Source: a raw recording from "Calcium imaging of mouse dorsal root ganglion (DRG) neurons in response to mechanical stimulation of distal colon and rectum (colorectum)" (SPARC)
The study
The authors image mouse dorsal root ganglia (DRG) ex vivo, still connected to the colorectum, in warm Krebs solution, while stimulating the colorectum mechanically (distension, mucosal shear) or chemically, to characterize its sensory neurons and map where they lie.

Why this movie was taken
It is one of many recordings collected across ganglia, mice and stimuli, not chosen for what it shows. T13 DRG, female mouse, 16 weeks, zymosan group. The file name suggests graded distension (15 to 60 mmHg), but this is not certain and onset times are not recorded. VGLUT2 sensory neurons express GCaMP6f (brighter when calcium rises); only a small share of a ganglion's neurons serve the colon. Top: widefield fluorescence, reduced in size. Bottom: same field, aligned, each spot's rise over baseline relative to its surroundings (black none, white 4%), lightly smoothed; it hides field-wide changes, and movement, focus shifts or debris can light it up. Rings or crescents during shifts are probably dust. 175 frames, 0 to 34.8 s, one in 12 kept, so brief events can be missed. Scale not recorded.

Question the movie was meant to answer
Do any neurons in this ganglion change their calcium signal during the stimulus, and if so where and when?

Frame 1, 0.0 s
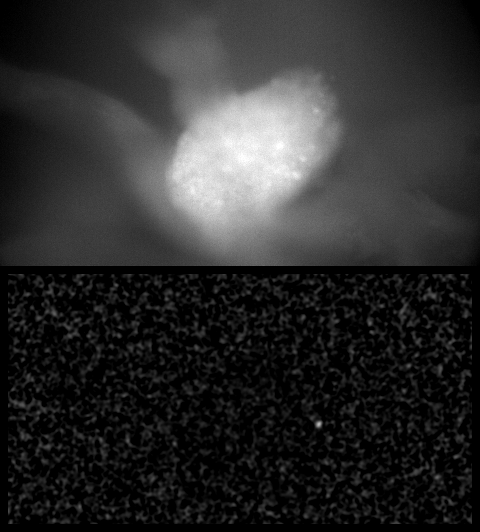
The ganglion holds the cell bodies of sensory neurons, each sending one axon branch out to peripheral tissue and another into the spinal cord. Here it is the bright oval with paler strands running from it, probably nerve and root. VGLUT2 neurons, a large glutamatergic class that includes many nociceptors, carry GCaMP6f. In colon afferents, stretch opens mechanosensitive channels in the endings, and action potentials travel to the ganglion. When they invade the soma, voltage-gated calcium channels open and GCaMP6f brightens within a fraction of a second, then fades over a second or so as calcium is cleared. Distension, if that is the stimulus, should therefore light up only the few neurons that serve the colorectum; zymosan, an inflammatory agent, can sensitise such afferents in other work.

At the start the ganglion looks mostly quiet. Its general glow is resting GCaMP6f fluorescence plus out-of-focus light from packed somata, and the few brighter cells may simply express more indicator or hold more resting calcium. The baseline-corrected map shows only noise across nearly all of it, except one compact spot at the margin, beside several bright somata. That could be a neuron already active, perhaps spontaneously, but one frame cannot exclude movement or debris.

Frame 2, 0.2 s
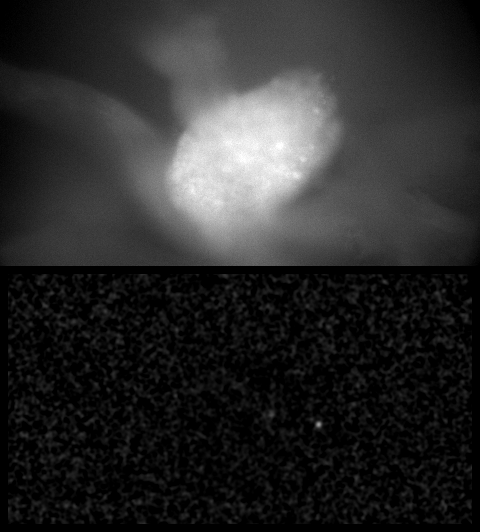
Over this fifth of a second the ganglion stays mostly quiet, but the compact spot at its margin holds its place and already weakens, from about 2.1 to 1.7 percent. That suits a soma clearing calcium after a recent volley: GCaMP6f takes longer than this to dim, so a few continuing spikes would look similar. A fixed speck or a slight focus change at a bright edge could also persist, so its time course will have to decide.

A fainter patch appears in the ganglion's interior, near one of the brighter somata. At almost one percent it is well above the flicker around it, so a second neuron is probably beginning to fire, although one frame cannot establish a response. The other somata show no distinct rise, so there is no sign of the several-neuron recruitment a strong distension might produce. With stimulus onset unrecorded, neither spot can be tied to the colon.

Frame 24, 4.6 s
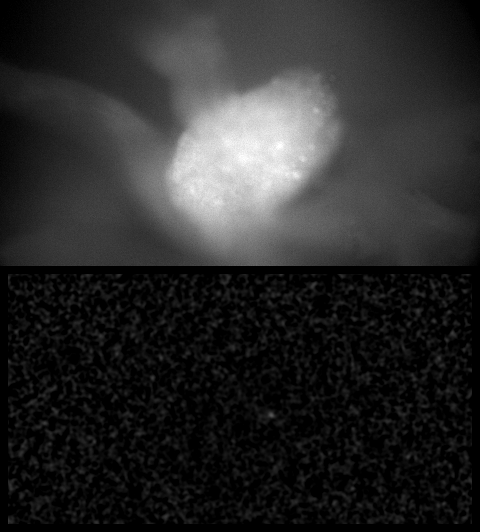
At least two sensory neurons now appear to be firing, each on its own schedule. The marginal spot fades to near the noise by about 1.2 s, then flickers back twice, to a little under one percent at 2.4 s and again at 3.6 s, as expected if a soma clears calcium after a burst and then receives smaller ones. A fixed speck would not do this.

The interior patch stays in one place: it sags to about half a percent by 1.2 s, climbs to about two percent at 2.4 s, then declines slowly and is still near one percent at 4.6 s. This quick rise and slower fall fits spikes opening voltage-gated calcium channels, followed by pumping and buffering. GCaMP6f alone would fade faster, so a few further spikes probably stretch the decline. Both spots are small, which suits small-diameter somata or cells only partly in focus.

Their different timing, while the ganglion stays put, argues against shared movement or focus drift. The other somata show no clear rise. Sparse firing could be spontaneous or driven from the colon, and these frames cannot say which.

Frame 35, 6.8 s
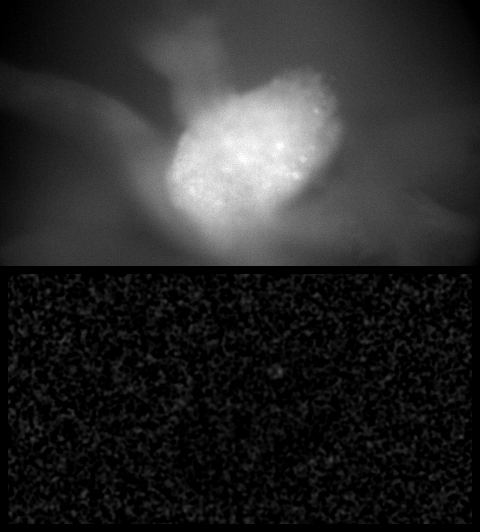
The interior neuron finishes recovering: its patch is faint by 5.4 s and gone by 6.0 s, as its soma clears the calcium left from its last spikes.

Between about 5.6 and 6.2 s the whole ganglion, with its root and nerve, then shifts by a few hundredths of a soma width and stays there. The colorectum filling and tugging gently on the attached nerve would do this, so a pressure step may have begun here; that is an inference, since no pressure record confirms it. Neither the marginal nor the interior neuron answers the shift, so their earlier firing was probably ongoing rather than driven by this step.

Two new candidates appear, both weak. One, deeper in the interior, rises at 5.4 to 5.8 s and is gone by 6.0 s; its streaked shape and its coincidence with the shift make tissue motion more likely than a soma. The other, a small ring nearer the upper edge, is distinct only at 6.8 s. A soma with calcium signal around an indicator-poor nucleus could look like this, but so could dust, so it needs to persist.

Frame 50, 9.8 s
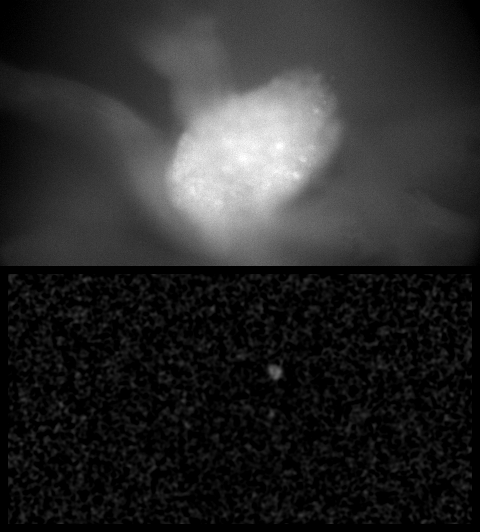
A third sensory neuron, near the ganglion's upper edge, now seems to be firing in a sustained way. The faint ring from 6.8 s persists, fills into a compact soma-sized spot by 7.4 s at about 1.4 percent, and then stays near 1.5 percent up to 9.8 s. GCaMP6f would dim noticeably within that time after a single burst, so calcium is probably still entering with continuing spikes. A climb lasting under a second followed by a plateau suggests that entry and clearance soon came close to balance. The spot holds its place and the ganglion does not shift again, so passing dust or movement is unlikely.

The rise begins about a second after the ganglion's small shift. If that shift marks a pressure step, this cell behaves as a slowly adapting afferent would during held distension, but ongoing spontaneous firing would look similar. The marginal neuron stays quiet. The interior neuron gives a brief, weak rise to about 0.9 percent near 9.6 s, at the same place as before, so it is probably firing a few more spikes.

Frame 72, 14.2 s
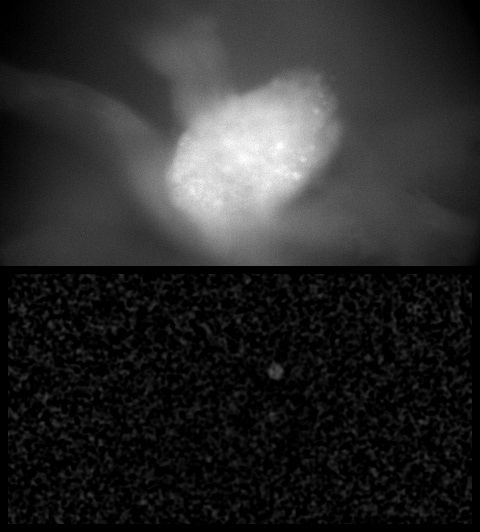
The neuron near the upper edge keeps its calcium raised throughout, peaks and then slowly loses ground: its spot reaches about 1.8 percent at 10.8 to 11.0 s, holds near 1.5 percent to 12.4 s, and has fallen to about one percent by 14.2 s, always in place and soma-sized. One burst would have largely cleared by now, so spikes are probably still arriving at a falling rate. Slow calcium release from mitochondria after earlier firing could also prolong the tail.

The ganglion meanwhile slips back at about 10.6 s and is displaced again at about 12.4 s, further than before. A stay of nearly five seconds, a short return and a larger second displacement resemble the five-second rising pressure steps used in related work [PMC6513768]. If so, this cell's calcium outlasts the release between steps and gains nothing from the second one, so it does not simply follow pressure. Its smooth course across both shifts argues against a movement artefact.

No other neuron joins convincingly. The interior neuron flickers weakly near 11.2 and 13.8 s, and the marginal neuron stays near the noise.

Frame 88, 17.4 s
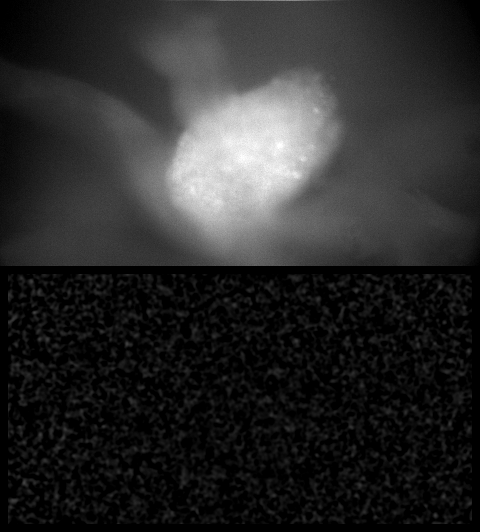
The neuron near the upper edge finishes its long response and returns to baseline. Its spot weakens in place from 14.2 s, is only a faint trace at 16.4 s and is lost in the noise by 17.4 s, so calcium stayed raised for about ten seconds in all. The fade has no sharp break, which suits firing that thinned out and stopped, leaving pumps and mitochondria to remove the remaining calcium.

The interior neuron fires again: the small spot that brightens to about 1.2 percent at 14.6 s, falls by 15.8 s and returns briefly near 17.0 s lies exactly where that cell peaked at 2.4 s. Repeated small bursts at one site fit a soma better than a speck. The marginal neuron may also give a few spikes, rising weakly near 15.4 to 15.8 s. These cells peak while the upper neuron declines, so they do not share one time course.

The ganglion slips back to its undisplaced position at about 17.1 s. If that is the end of a pressure step, the upper neuron had almost recovered before it, so adaptation or the end of a spontaneous bout explains its fade better than falling pressure.

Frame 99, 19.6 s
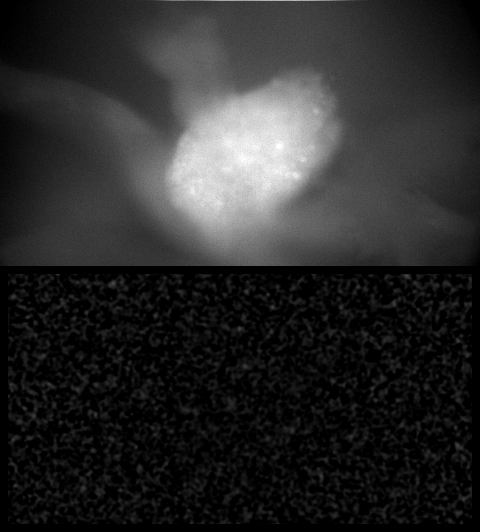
The ganglion is quiet: from 17.4 to 19.6 s no sensory neuron raises its calcium clearly above the flicker, and the three clearest responders (the marginal, interior and upper-edge somata) settle to baseline. The upper-edge neuron does not rebound after its ten-second response, so its firing has probably stopped or become too sparse for calcium to build up between spikes.

This holds even though the ganglion is displaced again at about 18.7 s, by slightly more than on the previous occasion. If a third, stronger pressure step begins here, none of these cells answers it in its first second. An afferent with a high threshold or a slow build-up of calcium could still respond later. Single spikes, or activity in deep, out-of-focus somata, could also go unseen.

The same shift, passing without a spot lighting up at any of the earlier responders, shows that movement of this size does not by itself mimic a neuronal response here.

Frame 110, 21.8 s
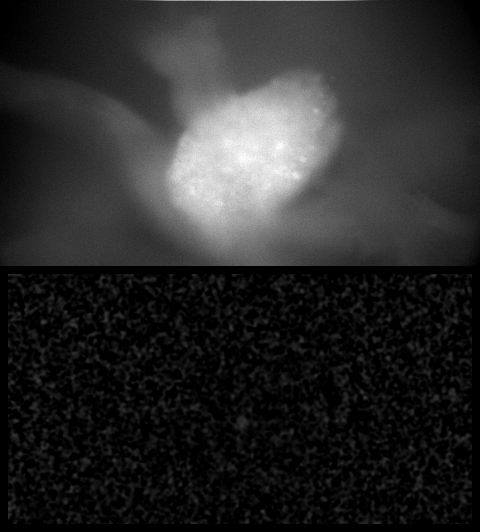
The ganglion's lull ends with one weak, local event: a sensory neuron near the centre of the ganglion, at or beside one of its brightest somata, probably fires a few spikes. Its patch is absent at 21.0 s, appears at 21.4 s and stays in place, still faint, at 21.8 s. The onset within 0.4 s suits spikes invading the soma and opening its calcium channels, and the soft, roughly soma-sized outline suits a cell lying slightly out of focus. Barely above the flicker, it is a candidate rather than an established response. A slight focus change at a bright soma could also produce it, although the other bright somata show no matching change and the ganglion keeps its position.

The marginal and upper-edge neurons remain at baseline, so there is no joint recruitment. The start comes about 2.7 s after the ganglion's last displacement, with no new shift. If the displacement marks held pressure, this would be a late recruitment within the step rather than a response to its onset; spontaneous firing could look the same.

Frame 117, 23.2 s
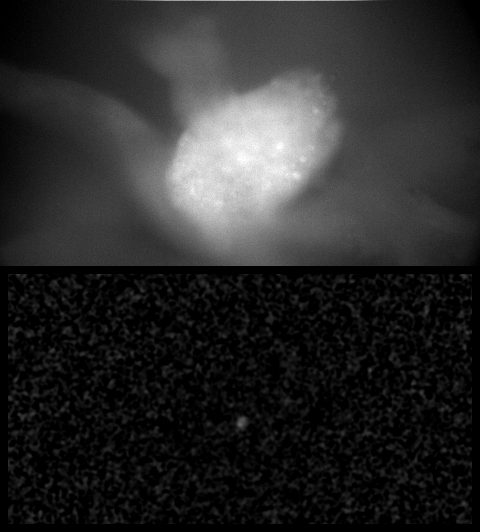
The neuron at the ganglion's centre is now firing repeatedly, which makes it a probable response. Its calcium signal holds near 0.8 percent until about 22.6 s, then climbs through 22.8 and 23.0 s to about 1.3 percent at 23.2 s, its highest level yet, always in the same soma-sized spot over one of the brightest cells. A single brief volley would have faded over this time. Spikes therefore probably kept arriving through the level phase, about as fast as calcium was cleared, and then came faster.

The rise is still only about one percent, probably because glow from neighbouring and deeper somata dilutes the cell's own change. Other bright somata stay flat and the ganglion does not shift, which makes a focus or position change less likely. The marginal and upper-edge neurons remain silent, so this cell is active alone. A plateau would suggest sustained firing; whether the colon drives it is not shown.

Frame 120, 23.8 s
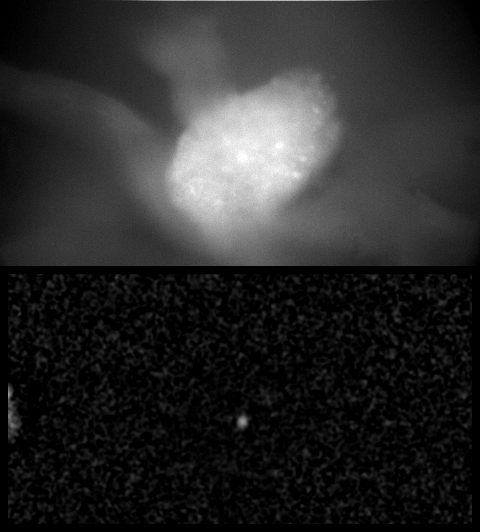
The central neuron keeps firing: its calcium climbs through 23.4 and 23.6 s to a new high of about two percent at 23.8 s, in the same soma-sized spot, which has become rounder and more even. With about two seconds since the first sign of activity and the signal still rising, entry through voltage-gated channels must be outpacing clearance, so spikes are probably arriving faster than in the opening volley. A climb this steady suits a train whose calcium adds up. The cell also stands out slightly more in the raw fluorescence, while its bright neighbours stay flat, which further weakens a focus shift.

At about 23.5 s the ganglion slips back toward its undisplaced position, and a broad patch lights up at the field's edge, well outside the ganglion where there are no somata. The two together point to tissue moving, perhaps as colonic pressure is released, rather than to a neuron. The climb began before this shift, and the same cell stayed flat through five earlier shifts, so movement alone does not explain it.

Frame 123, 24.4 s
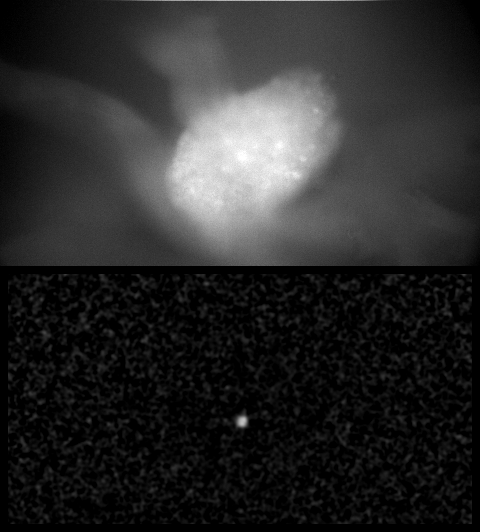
The central neuron is still accumulating calcium: its signal climbs from about two percent at 23.8 s to nearly three percent at 24.4 s, but each step is smaller than the last. Three seconds in, calcium entry still outpaces clearance by pumps and mitochondria, though the two are drawing closer, so spikes are probably arriving at a steady rather than a rising rate. GCaMP6f binds calcium cooperatively, so part of the earlier steepness may come from the indicator rather than from faster firing. The signal strengthens without spreading beyond one soma, and the neighbouring bright somata stay flat, as expected if this cell alone is driven through its own axon.

The patch outside the ganglion peaks at 24.0 s and is gone by 24.4 s, while the ganglion keeps its new position and the neuron keeps climbing. The patch is therefore probably a brief tissue movement tied to the shift, and the neuron's signal does not follow it. If the shift marks a pressure release, calcium goes on rising after it, so firing outlasts the stimulus or is independent of it.

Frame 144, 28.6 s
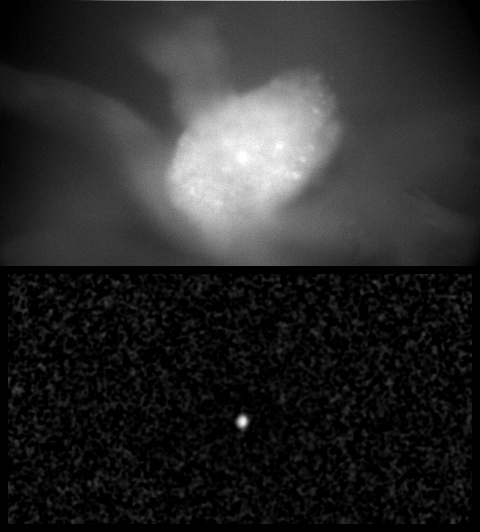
The central neuron keeps firing and reaches its highest calcium yet, but in steps rather than one smooth climb. Its signal touches about 2.9 percent at 24.6 s, sags to 2.5 percent at 25.2 to 25.4 s, returns to about 2.8 percent by 25.8 s, then climbs again from 26.6 s to 3.5 percent at 27.2 s and stays near there to 28.6 s, close to the map's ceiling. Spikes probably slowed, then quickened. Seven seconds after onset, one burst would have faded, so this is sustained firing.

The ganglion is displaced again at about 25.1 s and stays so. If this is a fourth pressure step, the second climb falls within it.

A second cell, near the ganglion's upper edge, fires two brief volleys: its spot rises to just over one percent at 26.2 to 26.6 s and again at 27.6 to 28.2 s, at the same place both times, and falls back between. It lies more than two soma widths from the earlier upper-edge responder, so it is probably a different neuron. Both volleys come while the ganglion is displaced, as a high-threshold afferent's might, but spontaneous bursts would look alike.

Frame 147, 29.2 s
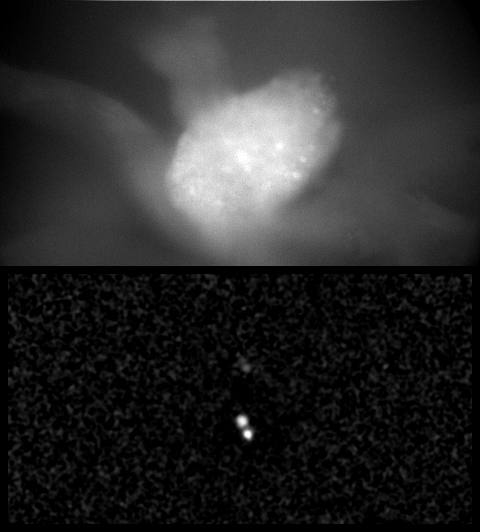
A second sensory neuron, directly beside the central one, abruptly starts firing. Its soma is silent at 28.8 s, clearly raised at 29.0 s and at the map's 4% ceiling by 29.2 s. A climb this steep, against several seconds for its neighbour, suits a dense opening burst that drives calcium in through voltage-gated channels far faster than it is cleared. The central neuron stays high in its own place, other bright somata remain flat and the ganglion does not shift, so tissue movement is unlikely.

The start comes about four seconds into the ganglion's present displacement. A higher-threshold or slowly recruited afferent would look like this if that marks held pressure, but so would a spontaneous burst. In mice with colonic inflammation, gap junctions couple more of the satellite glia around different DRG neurons, and more neuron pairs too [PMC4602093]. Coupling is possible here, though the central cell fired for over seven seconds without visibly recruiting this one.

The upper-edge cell that fired two brief volleys in the previous seconds lights up again at 29.2 s, so it is starting another almost together with the second neuron.

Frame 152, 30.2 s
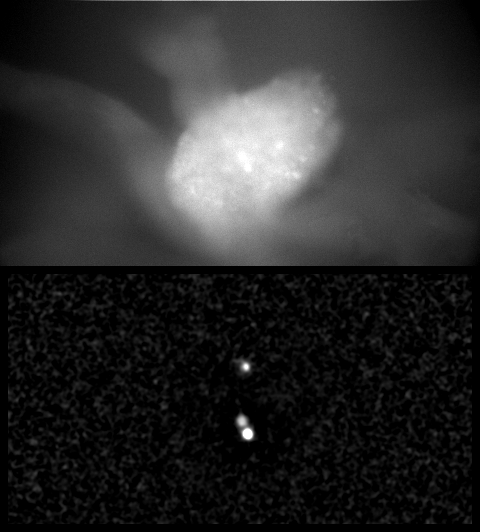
The neuron near the upper edge now fires its strongest burst, so three cells are strongly active together for the first time. Its faint signal persists at 29.4 s, sharpens into a compact spot by 29.6 s and reaches about 3.5 percent by 30.2 s, three times its earlier volleys at this spot, so spikes probably keep arriving. It lies more than two soma widths from the first upper-edge responder and is probably a different cell. A dimmer fringe beside it could be a second soma or out-of-focus light.

The second neuron keeps loading calcium: its map signal is clipped at the ceiling, but its raw fluorescence has risen by at least ten percent. The central neuron appears to slip back, yet its own fluorescence does not fall; its bright neighbour lowers its surround-corrected value, so there is no evidence that its firing has adapted.

Near-simultaneous onset in two separated cells favours a shared drive, such as sustained colonic pressure, over soma-to-soma coupling, which would act mainly on neighbours. Coincident spontaneous bursts remain possible. At about 30.1 s the ganglion starts to slip back, perhaps as pressure is released.

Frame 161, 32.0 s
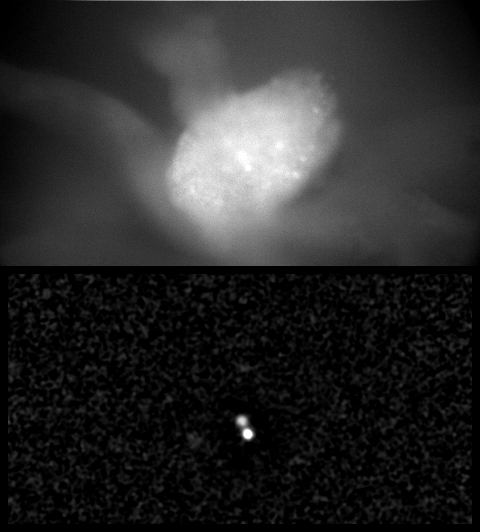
The upper-edge neuron stops firing while the two central neighbours stay active, so the three cells do not switch off together. Its calcium signal is still strong at 30.4 s, drops sharply by 30.8 s, and dwindles to one percent at 31.6 s and almost nothing by 32.0 s. A fall this fast is close to what clearance and GCaMP6f unbinding alone would give, so few spikes probably arrived after about 30.4 s. It starts within about 0.3 s of the ganglion slipping back to its undisplaced position. If that marks pressure release, this cell stops with the stimulus, as a distension-sensitive afferent should.

The second neuron remains at the map's ceiling, though its saturated core shrinks slightly, suggesting its calcium is past its peak and firing has slowed. The central neuron holds at roughly three percent, with entry and clearance near balance. Both would be firing on after release, or on a schedule of their own.

A faint spot between the upper cell and the central pair rises to about 0.9 percent at 30.6 to 31.0 s; it could be a soma's brief volley or an effect of the shift. A broad, faint patch builds elsewhere in the interior from 31.6 s.

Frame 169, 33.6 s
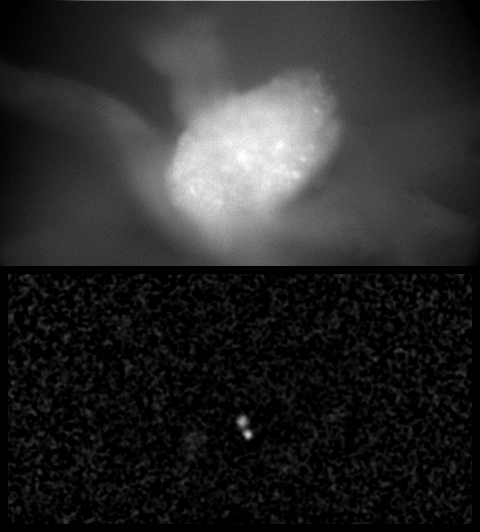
The two central neighbours are both losing calcium, the second faster than the first, so its firing has probably slowed sharply or stopped. Its signal stays at the map's ceiling to about 33.2 s while the clipped core shrinks, and falls to about 3.3% by 33.6 s. Its raw fluorescence shows the decline starting earlier: it is still about ten percent above rest at 32.4 s and only about four percent at 33.6 s, near the rate that clearance and GCaMP6f unbinding allow. The central neuron slips from a little over 3% to about 2.3%, more than ten seconds after onset, so it probably still fires, but more sparsely. Both declines begin roughly two seconds after the ganglion slipped back, so they do not track that movement; firing that outlasts a released stimulus, or two separate bouts ending, would fit.

The broad, faint interior patch persists in one place, strongest near 32.4 s, weaker at 33.0 s and back at 33.6 s. Its blurred outline suits a deep, weakly active soma whose light is scattered. The ganglion holds its position meanwhile, so movement is a poorer explanation, though a slight focus change remains possible.

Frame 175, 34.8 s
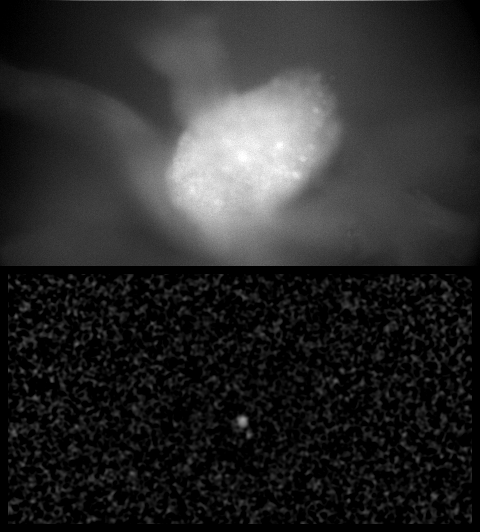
The second neuron has almost certainly stopped firing, while its central neighbour probably carries on. The second cell's calcium falls smoothly from about 3.3% to roughly 1.5% by 34.8 s. More than halving in just over a second is about what pumps, buffering and GCaMP6f unbinding would give with few new spikes. The central neuron dips to about 2% near 34.3 s and is slightly higher at the end, over thirteen seconds after onset, so some calcium is probably still entering, although its neighbour's dimming also flatters its surround-corrected value. That one soma recovers while the adjoining one stays raised argues against strong coupling between them.

The broad interior patch fades through 34.0 s and is lost by 34.4 s; it remains only a possible weak, deep soma.

The recording ends with a few neurons having responded at different times and for different durations, two of them side by side. This suits sparse colonic afferents with different thresholds and adaptation. The ganglion's repeated small shifts hint at when pressure was applied, but without a pressure record spontaneous firing remains possible.

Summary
DRG neurons carry signals from periphery to spinal cord. When spikes invade a soma, voltage-gated channels admit calcium and GCaMP6f brightens; clearance then dims it. Here most somata stayed flat while a few fired, mostly at different times. A marginal neuron was probably active at the start and flickered back at 2.4 and 3.6 s. An interior one peaked near 2.4 s and fired again, weakly, near 9.6 and 14.6 s. An upper-edge neuron rose from 6.8 s, peaked near 11 s and was lost by 17.4 s. A central neuron began near 21.4 s, climbed in steps to about 3.6% by 28.4 s and was still raised at 34.8 s. Its neighbour switched on abruptly at 29.0 s, rose by at least 10% in raw fluorescence and had mostly recovered by the end. A different upper-edge neuron fired briefly at 26.4 and 27.6 s, then strongly from 29.2 to 30.4 s.

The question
Largely yes, with stimulus timing inferred. Some neurons do change their calcium signal. The clearest are the two central neighbours (23.2, 29.2 and 34.8 s), the first upper-edge neuron (9.8 s) and the later one (30.2 s); the marginal and interior responses are probable, and the remaining faint patches unproven. Fixed positions, separate time courses and flat bright neighbours argue against movement or focus drift. No onset times are recorded, but the ganglion is displaced slightly four times, at about 6.0 to 10.6, 12.4 to 17.1, 18.7 to 23.5 and 25.1 to 30.1 s. Two other distension recordings of this ganglion show the same four-part pattern and a shear recording shows one long displacement, which fits the four 5 s pressure steps of related work [PMC6513768]. On that reading the marginal and interior neurons fired before any step, the first upper-edge neuron began about 1 s into the first, the central neuron late in the third, and the second central and later upper-edge neurons in the fourth. That fits thresholds but does not prove them: in a repeat with the same displacements (Lyr2_4) the central pair stayed silent. The map would also hide a ganglion-wide change.

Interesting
1. Adjacent somata had very different kinetics: one climbed over seven seconds, the other within about 0.4 s. They could be afferents with different thresholds and adaptation. I am confident of the difference, not its cause, since calcium buffering could contribute. Repeat pressure ramps with electrical recording of both cells would test it. A soma at the central neuron's position was also active for about 16 s in the shear recording, from about a second after its displacement began, so it may not be selective for distension.

2. The later upper-edge neuron fired only during the inferred fourth step, and its signal fell within about 0.3 s of the ganglion's return. It is the best candidate for a high-threshold colonic afferent; confidence is moderate, from one recording. The central pair stayed raised about two seconds longer. Logged pressure would test both; a gap-junction blocker would test coupling between the pair.

3. Firing before the first step, and bouts that outlast steps, could be ongoing activity, perhaps increased by zymosan. This is a guess. Recordings without distension, in zymosan and control mice, before and after cutting the colonic nerve supply, would show whether it is spontaneous and where it starts.

